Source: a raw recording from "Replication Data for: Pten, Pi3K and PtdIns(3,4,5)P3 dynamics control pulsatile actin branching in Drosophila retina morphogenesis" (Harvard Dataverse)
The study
The authors film live Drosophila retinas (pupal, inferred; exact age not recorded) and compare wild-type eyes with eyes in which Pten, Pi3K or Rac is altered, using reporters of junctions, F-actin, myosin II and signalling. Each ommatidium generally has four cone cells inside two primary pigment cells, surrounded by lattice cells and bristles.

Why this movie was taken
It is one of six one-minute laser-ablation movies, three from one wild-type eye and three from one pten3 mutant eye, made to compare how cell contacts respond to cutting. This is wild type, ablation 2 of 3, made about 2 min apart, so an earlier cut may be in view from the start. Grey is alpha-Catenin::Venus, marking adherens junctions. Face-on confocal view, single plane, 120 frames 0.5 s apart (archive note; no timestamps), 0 to 59.5 s; 0.050 µm per pixel. The time and position of the cut, and any pause for it, are not recorded; the cut is inferred to fall within the first few seconds. Images are cropped, lightly smoothed and enlarged 2x at fixed contrast; frame-to-frame graininess is photon noise. Out-of-plane movement cannot be followed.

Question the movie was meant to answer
After one cell-cell contact is cut in a wild-type retina, do the contact and its neighbours change position or shape, and if so how fast and how far?

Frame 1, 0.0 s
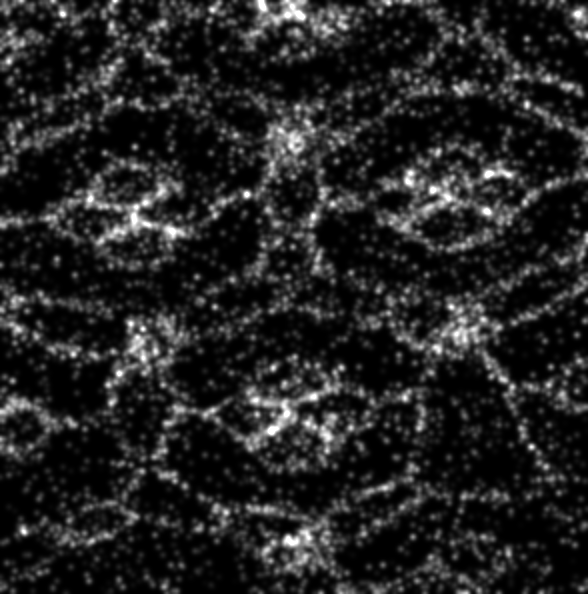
The wild-type retina is a sheet of epithelial cells held together by adherens junctions, where α-Catenin couples cadherin complexes to actin. Three ommatidia lie largely in view, each with four cone cells meeting at a short, strongly labelled central junction. Two primary pigment cells wrap each cone quartet, and their two mutual contacts run outward from it to the ommatidial rim. Narrow lattice cells separate neighbouring ommatidia, and the dense α-Catenin clusters are probably bristle groups, which sit at alternate corners of the lattice (PMC2737617).

In other retinal work, the initial speed at which the ends of a cut contact separate serves as a proxy for its tension (PMC5443664), and the final displacement reflects how far the surroundings can relax. Little movement would suggest low tension, strong restraint or an incomplete cut.

The two flanks of the lower-central ommatidium already differ. On its left, an elongated lattice cell below the bristle group pinches down onto a triangular cell, probably in the tertiary position, and both rims are drawn toward their very short shared contact. On its right, the same two positions form one tall, wide compartment with no dividing contact, as the earlier cut in this eye would leave. Faint, patchy borders elsewhere are probably thin junctions sampled by few photons; one frame cannot reveal tension.

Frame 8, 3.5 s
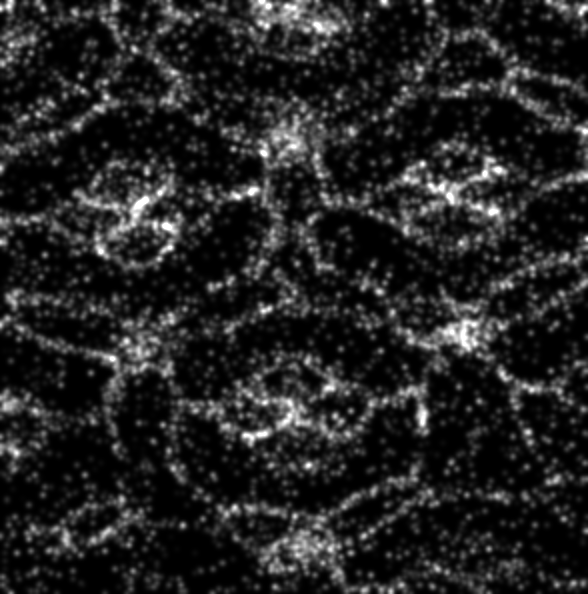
The retina now releases one lattice contact. Beside the lower-central ommatidium, the short contact between the elongated lattice cell under the left bristle group and the triangular cell below still pinches the two facing rims together at 1.0 s. Between about 1 and 2 s it gives way, and by 2.5 to 3.5 s its ends are moving apart, one toward the left-hand ommatidium and one toward the lower-central one. Just above the contact, the facing borders go from about 0.9 to 1.2 µm apart by 3.5 s, an opening of roughly 0.15 to 0.2 µm/s. Ends that separate in one direction at once, while the cone quartets and bristle groups stay put, fit a laser cut releasing a contact under tension.

The equivalent pinch between the two upper ommatidia does not open, a useful uncut comparison. On the lower-central ommatidium's right rim, a bright α-Catenin stretch borders the compartment that was already open; its ends do not move, so it is not part of this recoil.

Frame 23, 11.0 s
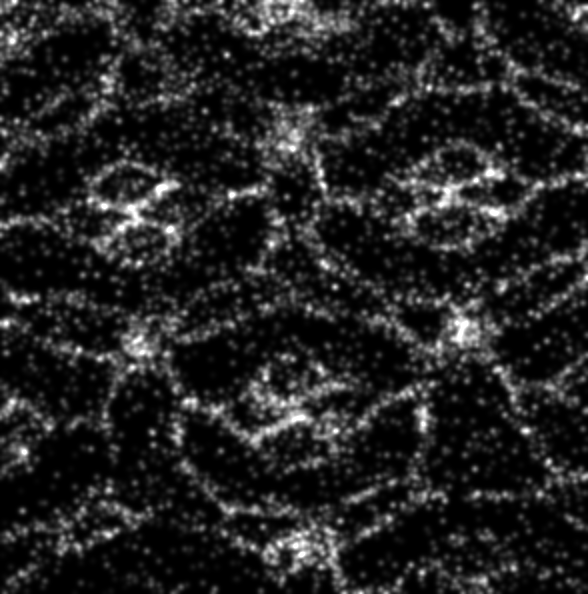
The cut contact keeps recoiling through 11.0 s, already more slowly. The borders just above it spread from about 1.2 µm apart at 3.5 s to 1.7 µm at 11.0 s, a mean of about 0.07 µm/s, less than half the starting pace. Such slowing is expected when released tension works against drag and against neighbouring cells that begin to bear the load. The dividing contact is gone, so the elongated and triangular lattice cells appear as one compartment; α-Catenin alone cannot say whether their membranes are also breached.

The lower-central primary cell loses the outward kink where the contact used to pull on its rim, and dense α-Catenin remains at that retracted end around 6 to 8 s. Midway between the separating borders, a faint upright strand stays where the contact was, perhaps a remnant of the cut junction.

The bright stretch on the opposite rim persists in place, fitting a local α-Catenin concentration. Lattice borders below the upper-right ommatidium vary from frame to frame without displacement, which photon noise can explain.

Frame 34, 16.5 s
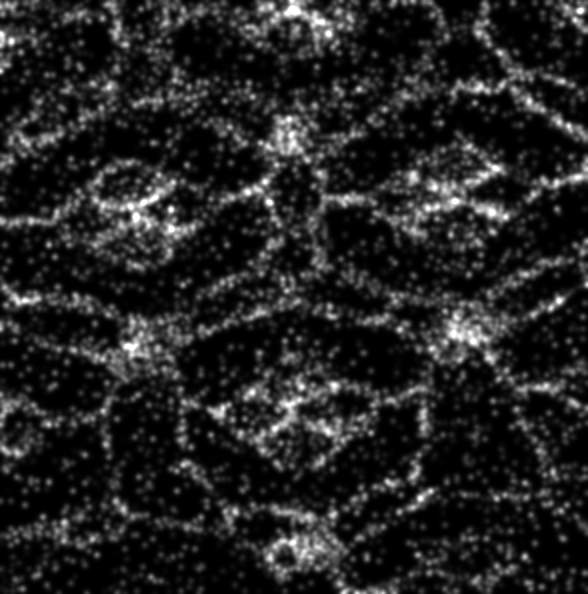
The tissue around the cut relaxes at a diminishing rate: the facing lattice borders go from about 1.7 to 1.9 µm apart between 11.0 and 16.5 s, near 0.03 µm/s. Both sides move outward by comparable amounts, so the contact was probably pulling on both neighbouring primary cells. No junction re-forms across the gap. The lower stretch of the left-hand border, where the contact ended, remains weak in α-Catenin, perhaps bleached or stripped by the laser.

The uncut lattice cells between the two upper ommatidia are a control. Their facing borders seem kinked in one frame and straighter in another, but averaged over seconds the neck stays about 0.6 to 0.7 µm wide, so this wavering is mainly photon noise. The contrast separates a real one-way recoil from flicker.

The bright stretch on the lower-central right rim keeps its place along an attached junction. The cluster below that ommatidium resolves into a small ring at 16.5 s, consistent with a bristle group.

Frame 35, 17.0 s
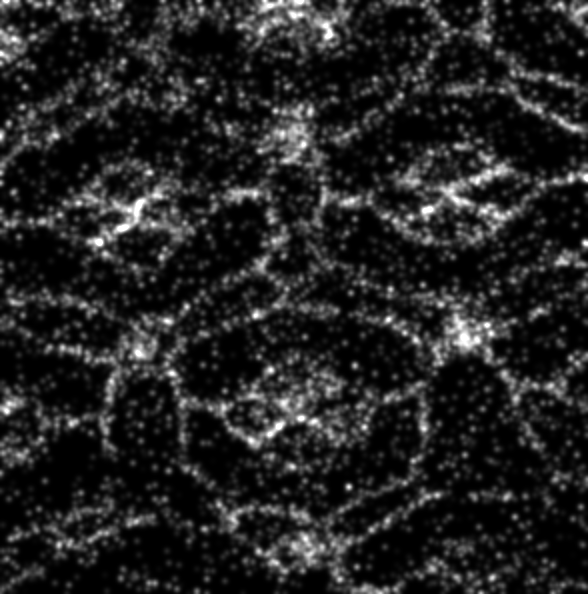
The retina does not visibly change in this half second, apart from the recoil already under way. At about 0.03 µm/s, the borders around the cut would move only some 0.015 µm between two frames, far below what one frame can show; they stand about 1.9 µm apart, with no junction across the gap.

All three cone quartets display different bright segments from the frame before, but their overall α-Catenin signal is within its usual scatter and their centres stay put. Sparse photons falling on stable adhesions explain this better than remodelling, a focus jump or a second cut. The same holds for the dimmed link above the upper-left ommatidium's primary-cell contact, whose end does not move.

Only a change that persists and goes one way over many frames, as at the cut lattice contact, can be read here as mechanics.

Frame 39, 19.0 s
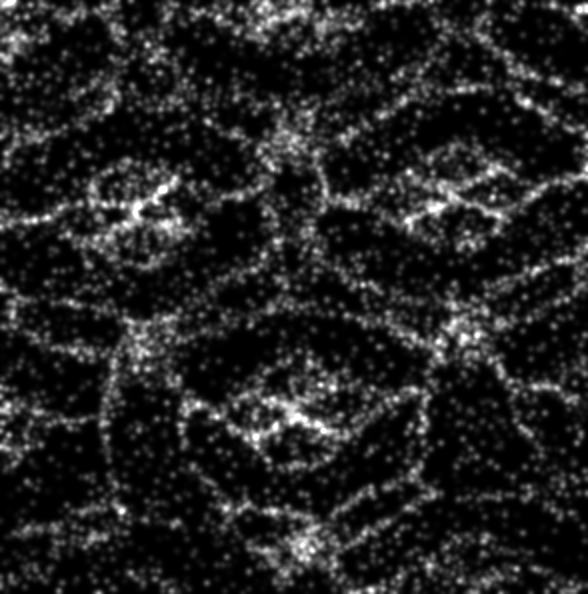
The gap left by the cut contact continues to widen, but by less than 0.1 µm between 17.0 and 19.0 s, to about 2.0 µm. The quick phase of the recoil is largely spent: the neighbouring primary cells and lattice junctions have taken up most of the load the contact carried. The lower-central primary-cell rim now runs as a smooth border where it had been pulled into a kink, and no α-Catenin line closes the gap.

Elsewhere the network holds. The link above the upper-left ommatidium's primary-cell contact reappears with its end unmoved, unlike the cut contact, whose ends separated and stayed apart. The cone junctions vary in clarity without changing neighbours, and the cone quartet nearest the cut has not followed the moving rim by more than about 0.1 µm.

The bright stretch on the lower-central right rim flares at 18.5 s and looks weaker at 19.0 s, within the flicker of a small patch seen with few photons.

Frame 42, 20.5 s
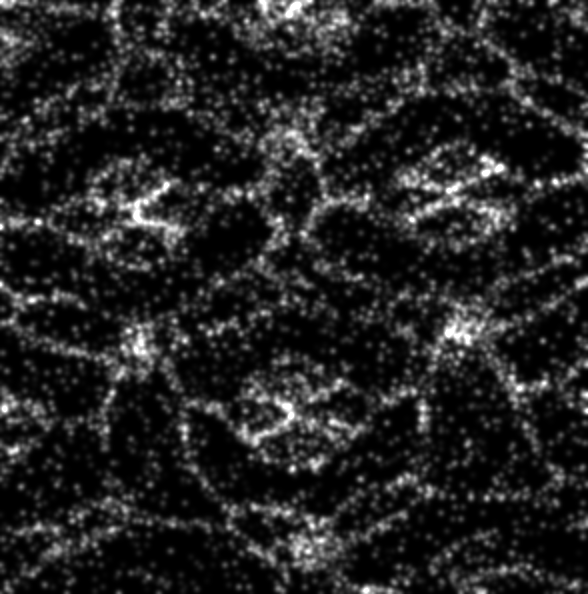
The cut side of the lower-central ommatidium is easing into a new balance, with the facing borders about 2.0 µm apart at 20.5 s and further movement over these 1.5 s below what can be resolved. The weak lower stretch of the left-hand lattice border persists near the former contact end, while the border on the lower-central side remains strongly labelled. The laser may therefore have removed α-Catenin unevenly from the two ends.

The lower-central ommatidium's upper rim breaks into scattered points at 20.5 s, and the lattice junctions beyond it lose definition. Their ends stay put and the summed α-Catenin signal is within its normal range, so this is sparse photon sampling of an intact junction, not another severed contact.

The uncut lattice cells between the upper ommatidia look more pinched in this frame, but their averaged neck width is unchanged. The bright right-rim stretch is again in its usual place, favouring stable local enrichment.

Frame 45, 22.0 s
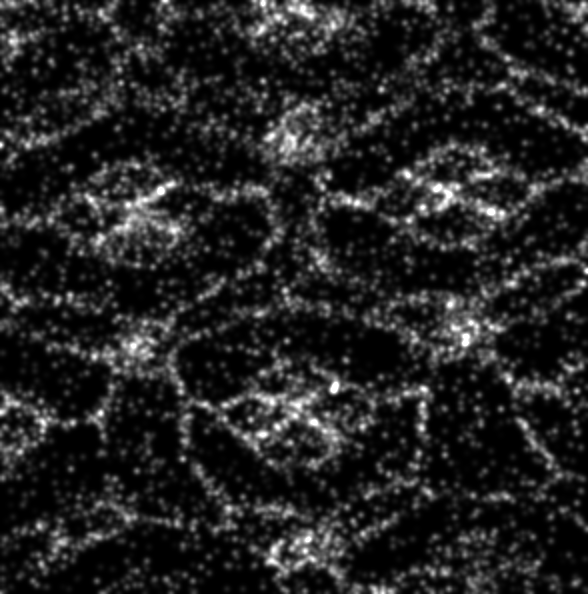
The neighbours of the cut contact have drawn back to about 2.0 µm apart by 22.0 s, from about 0.9 µm before the cut, and no replacement junction spans the space. The lost contact therefore had been holding both rims inward, and its removal lets the flanking primary cells adopt smoother outlines.

The lower-central ommatidium's upper rim is again a nearly continuous arc between the same corner clusters, as expected for an intact junction sampled by few photons. The uncut neck between the upper ommatidia keeps its width.

A compact α-Catenin-channel spot appears at the upper edge of the lower-central cone quartet at 21.5 s, and another lies on the quartet's upper-right rim at 22.0 s, each for one frame. They could be one fast-moving vesicle, two unrelated puncta or debris; two sightings cannot establish a track. The cone contacts around them stay closed.

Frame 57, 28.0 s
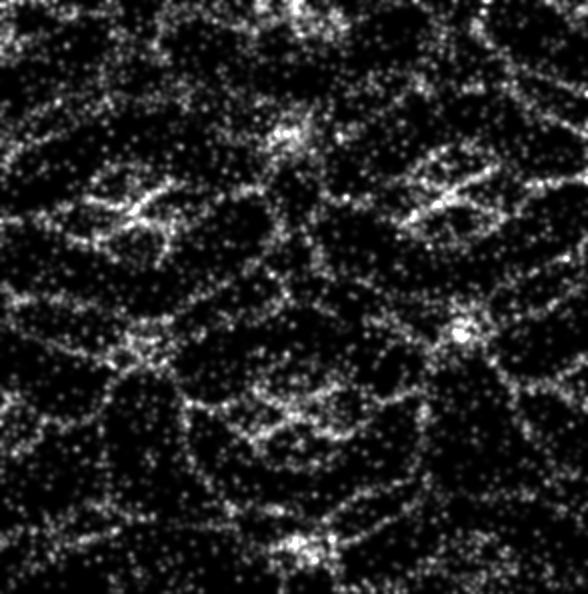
The recoil has passed into slow creep: from 22.0 to 28.0 s the facing borders go from about 2.0 to 2.1 µm apart, near 0.015 µm/s, roughly a tenth of the opening rate. A fast phase lasting several seconds followed by creep suggests that elastic tension is largely released while junctions and cortex around the gap continue to yield. Below the former contact, the lower lattice compartment also widens, so its corners are moving apart as well.

The uncut lattice cells between the two upper ommatidia seem to narrow and part within a second in single frames, but their averaged neck stays near 0.6 to 0.7 µm. Photon noise is sufficient; actomyosin-driven oscillation of lattice contacts, known in this tissue (PMC12848579), is not seen at this one.

The upper-left corner cluster of the lower-central ommatidium thins into finer junctions at 28.0 s without moving. The bright punctum on its cone quartet is gone, so it left no lasting mark.

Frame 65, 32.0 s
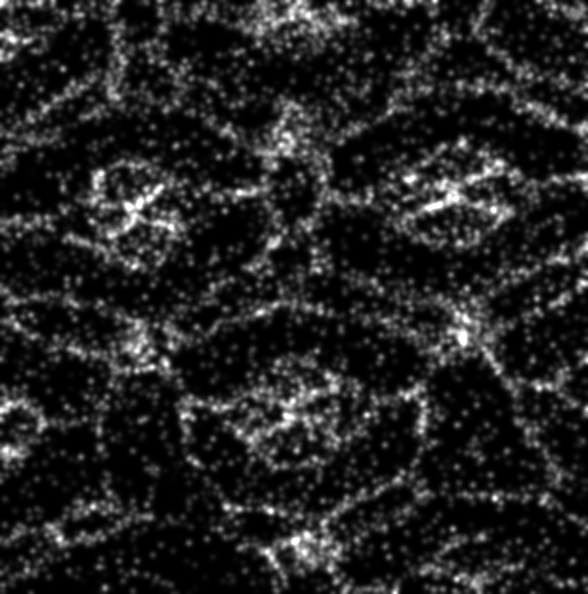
The tissue around the cut creeps by only about 0.05 µm from 28.0 to 32.0 s, leaving the facing borders near 2.15 µm apart. Half a minute after the cut, neither side has returned and no α-Catenin line joins them. Adhesion is therefore not rebuilt across the gap on this time scale, and the faint strand midway between the borders stays in place rather than following either one.

The narrowing between the two upper ommatidia shows what the cut side looked like before: a rounded lattice cell and a triangular one below it share a short contact at the neck, with both rims drawn toward it. The contact is present in averages of a few seconds and only seems to open and close in single frames.

The upper-right quartet's central junction changes in clarity, not in cell neighbours. The lower-central ommatidium's upper rim is again a smooth arc, and its bright right-rim stretch persists in place.

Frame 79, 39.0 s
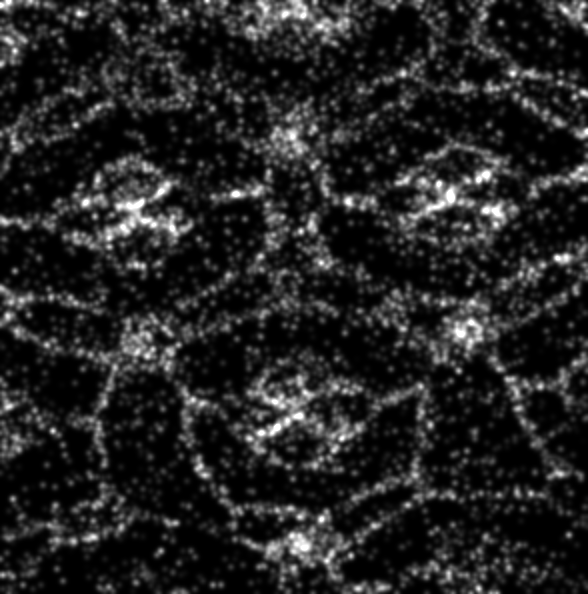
The cut side of the lower-central ommatidium widens slowly, from about 2.15 to 2.25 µm between 32.0 and 39.0 s, near 0.01 µm/s. The ommatidium's lower-left rim is now a nearly continuous, smoothly curved contact with dense α-Catenin where the severed contact once pulled on it. It is intact, but displaced inward: this is the primary cell's edge after release, not the cut line itself.

On the right flank, the compartment already open at the start is about 2.65 µm wide at mid-height and has grown by roughly 0.1 µm in this recording. Slow yielding thus seems to outlast the first minute after a cut, as expected if lattice cells do not quickly re-form the contact.

The uncut neck between the upper ommatidia stays constant. A small ring about 1 µm across in the upper-right corner cluster at 39.0 s, and puncta on the upper-right cone quartet, do not alter cell neighbours.

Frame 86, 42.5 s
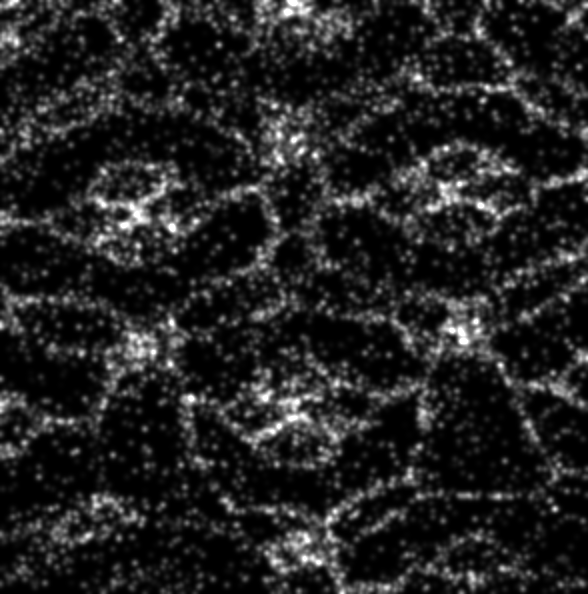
The released lattice borders are nearly settled at about 2.3 µm apart by 42.5 s, with no sign that either rim is being drawn back. Lasting displacement without return implies that the lost contact was a load-bearing link and that nothing has yet replaced it.

The lattice between the two upper ommatidia shows why loss of so short a contact matters. A faint bridge closes off the rounded cell above at 41.0 s and is suggested again at 42.5 s, fitting two stacked lattice cells sharing a contact well under 1 µm long. The averaged neck there remains 0.6 to 0.7 µm wide, so wider or tighter views in single frames are photon noise.

The lower-central ommatidium's lower-left rim is continuous at 41.0 s and patchier at 42.5 s without displaced ends, a sampling effect on the relaxed border. The cone quartets and bristle groups keep their positions.

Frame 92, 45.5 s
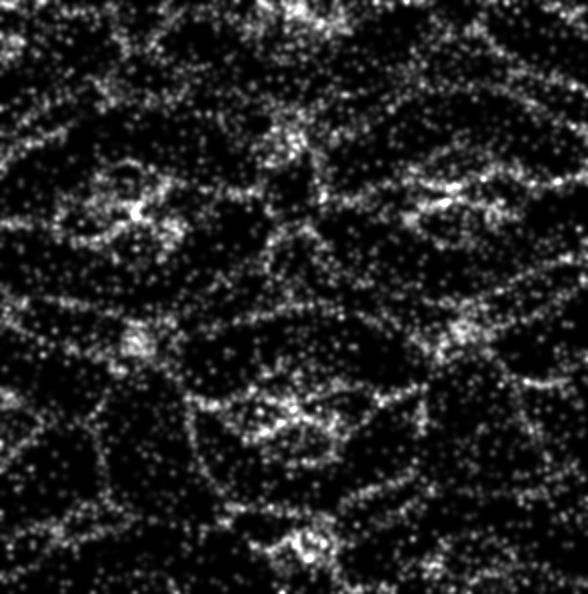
The cut region creeps at the limit of resolution, from about 2.3 µm at 42.5 s to barely more at 45.5 s, while the compartment left by the two lattice cells keeps a single outline. Its faint central strand remains near the site of the lost contact, separate from both borders, and does not develop into a junction between them.

Between the two upper ommatidia, an arched α-Catenin bridge at 45.5 s again closes the rounded lattice cell from the triangular one below. This supports two stacked cells sharing a short contact, the arrangement lost on the cut side. Its comings and goings within half a second are photon sampling, not adhesion forming and breaking.

The upper-right quartet's central junction looks split into two strands at 44.0 and 45.5 s, but averaged over seconds it keeps one stable crossing and the cone cells keep their neighbours. The lower-central ommatidium's lower-left rim is continuous and smoothly curved.

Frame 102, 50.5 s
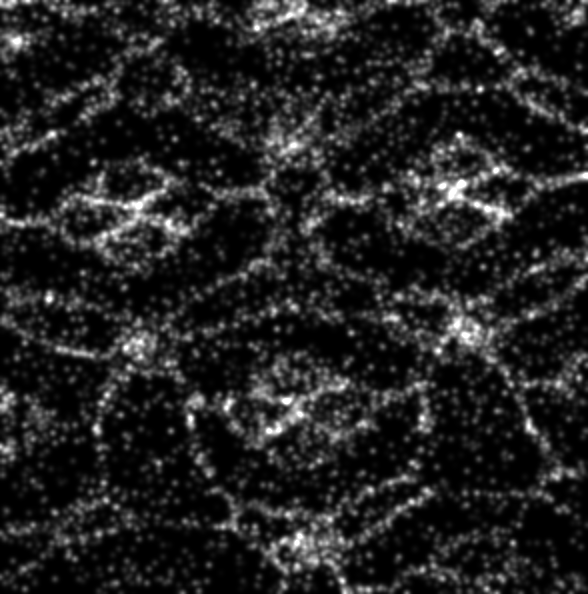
The gap left by the cut contact is now about 2.35 µm wide, having grown by roughly 0.05 µm since 45.5 s. The lower-central primary-cell contact has followed the relaxing rim a little: its outer vertex lies about 0.3 µm further toward the cone quartet than at the start, while the quartet itself has hardly moved. The primary cell therefore seems to absorb the displacement.

That same left primary-cell contact looks interrupted at 50.5 s, yet averages around this moment show it unbroken, so the break is sparse α-Catenin sampling rather than damage.

Below the small rounded lattice cell of the uncut neck, the borders form a narrow neck at 49.5 s and look 1 to 1.5 µm apart at 50.5 s without a clear bridge; averaging restores the same short contact and width as before. The upper-right quartet shows one branched central junction and keeps its neighbours.

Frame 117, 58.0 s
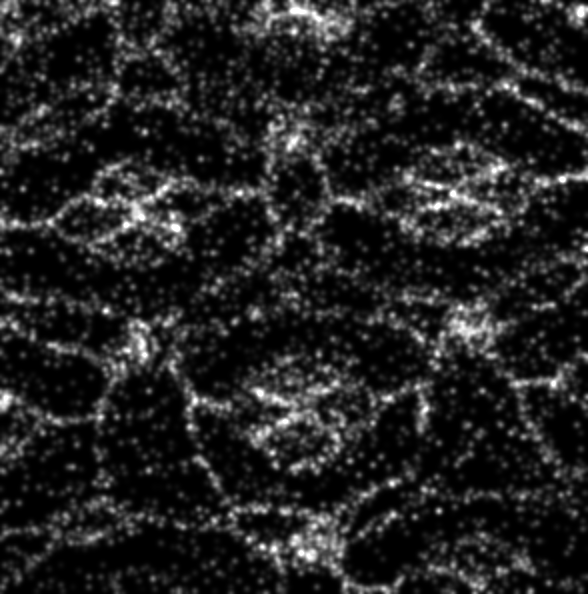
The wild-type lattice remains open at the cut near the end of the minute: the facing borders stand about 2.4 µm apart at 58.0 s, and no junction has re-formed between them. Since 50.5 s they have moved by less than 0.1 µm, so the surroundings have almost reached a new balance in which the primary-cell rims and remaining lattice junctions carry the load.

The lower-central ommatidium's left primary-cell contact is visible again, ending on the relaxed rim, which confirms that it was not severed. The right flank's earlier compartment is also still widening slowly, to about 2.75 µm at mid-height.

Between the upper ommatidia, the small rounded cell closes below at 55.5 s and again at 58.0 s, with borders diverging beneath, as expected for two stacked lattice cells with an intact short contact. The upper-right quartet's central strands vary in clarity without neighbour exchange.

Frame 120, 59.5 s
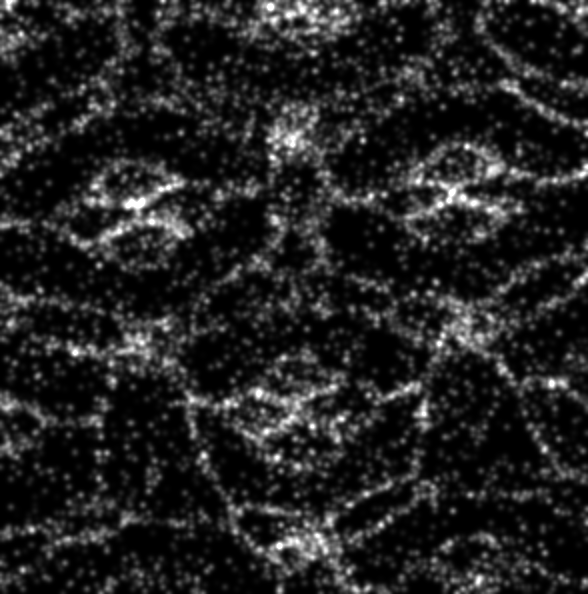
The wild-type retina ends the minute in a changed force balance. The two rims that met near the cut lattice contact are about 2.4 µm apart, against 0.9 µm before it, and the widening has slowed to about 0.01 µm/s. The elongated and triangular lattice cells still appear as one compartment, with a faint stationary strand inside and a weakly labelled stretch on the left-hand border where the contact ended. No new α-Catenin junction has closed it.

The relaxed lower-left rim curves smoothly, and the left primary-cell contact can be followed from its displaced vertex almost to the cone quartet. The lower-central right rim again runs down to its lower corner, so the gap seen there at 58.0 s was undersampled label.

The uncut neck and the cone quartets keep their arrangement; the bright point at the upper-right quartet's centre is within ordinary flicker. The recoil shows that this short contact bore tension. Its size in newtons, and any movement out of plane, remain unknown.

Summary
Lattice cells join around each ommatidium through α-Catenin-rich junctions whose tension is balanced by neighbouring contacts and primary-cell rims. On the lower-central ommatidium's left, an elongated lattice cell under the bristle group and a triangular cell below it (probably the secondary and tertiary positions) share a contact under about 0.5 µm long, which draws both facing rims inward. Between about 1 and 2 s this contact gives way, presumably at the laser cut. Its ends part at once, quickly and then ever more slowly; the rim kink flattens, and the two cells appear as one compartment with no junction re-formed by 59.5 s. The cone quartets, bristle groups and the uncut equivalent neck between the upper ommatidia hold still, so this is not drift. The matching compartment on the right is the earlier cut: this eye's first recording shows its contact opening. The flicker of other junctions is mostly photon noise.

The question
Yes: one lattice contact was cut, and its neighbours moved. Taking 0.050 µm as the pixel size before enlargement, the borders just above the contact stood about 0.9 µm apart before the cut, 1.2 µm at 3.5 s, 1.7 µm at 11 s, 1.9 µm at 17 s, 2.1 µm at 28 s and 2.4 µm at 59.5 s, each uncertain by about 0.1 µm; just below it they went from about 1.3 to 2.9 µm. Opening began at roughly 0.15 to 0.2 µm/s, had a fast phase of about 5 to 7 s and ended as creep near 0.01 µm/s, as expected for damped recoil. The primary-cell contact's rim vertex moved inward 0.3 to 0.4 µm. The same place, uncut in this eye's first recording, changed by less than 0.1 µm in a minute. The exact cut time and any out-of-plane movement remain unknown, so the initial speed is approximate. In other retinal work such speeds serve as a proxy for tension (PMC5443664).

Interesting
1. The primary-cell rim loses its outward kink within seconds of the cut and becomes a smooth border. Lattice contacts may therefore pull on primary cells and help shape the ommatidium; scalloped primary-cell borders are known to smooth out later in pupal development (PMC12848579). Fairly sure of the pull; test by tracking rim curvature in repeated cuts with myosin II inhibited or reduced.

2. Displacement stays local: the lower-central rim at the former contact moves about 1 µm inward, the primary-cell vertex 0.3 to 0.4 µm, and the cone quartet no more than distant quartets do. The primary cell may absorb the deformation and shield the cone cells. Moderately sure for this plane; test with volumetric imaging and cuts at lattice, primary-cell and cone-cell contacts.

3. The lattice does not rebuild a cut contact quickly. The right-hand compartment, opened in the previous recording, creeps from about 2.55 to 2.75 µm at mid-height here, and the left one is still open in the third recording. Each keeps a faint central strand, perhaps a junction remnant. Sure of the persistence, unsure of the strand; test with membrane label and longer filming, asking whether the two cells stay separate.

4. A short α-Catenin-rich stretch on the right rim lies just above the first cut's contact and is already bright before that contact opens, so it is neither a laser mark nor a response. It may be a reinforced adhesion. Low confidence about function; test with F-actin and myosin II reporters and photobleaching recovery.

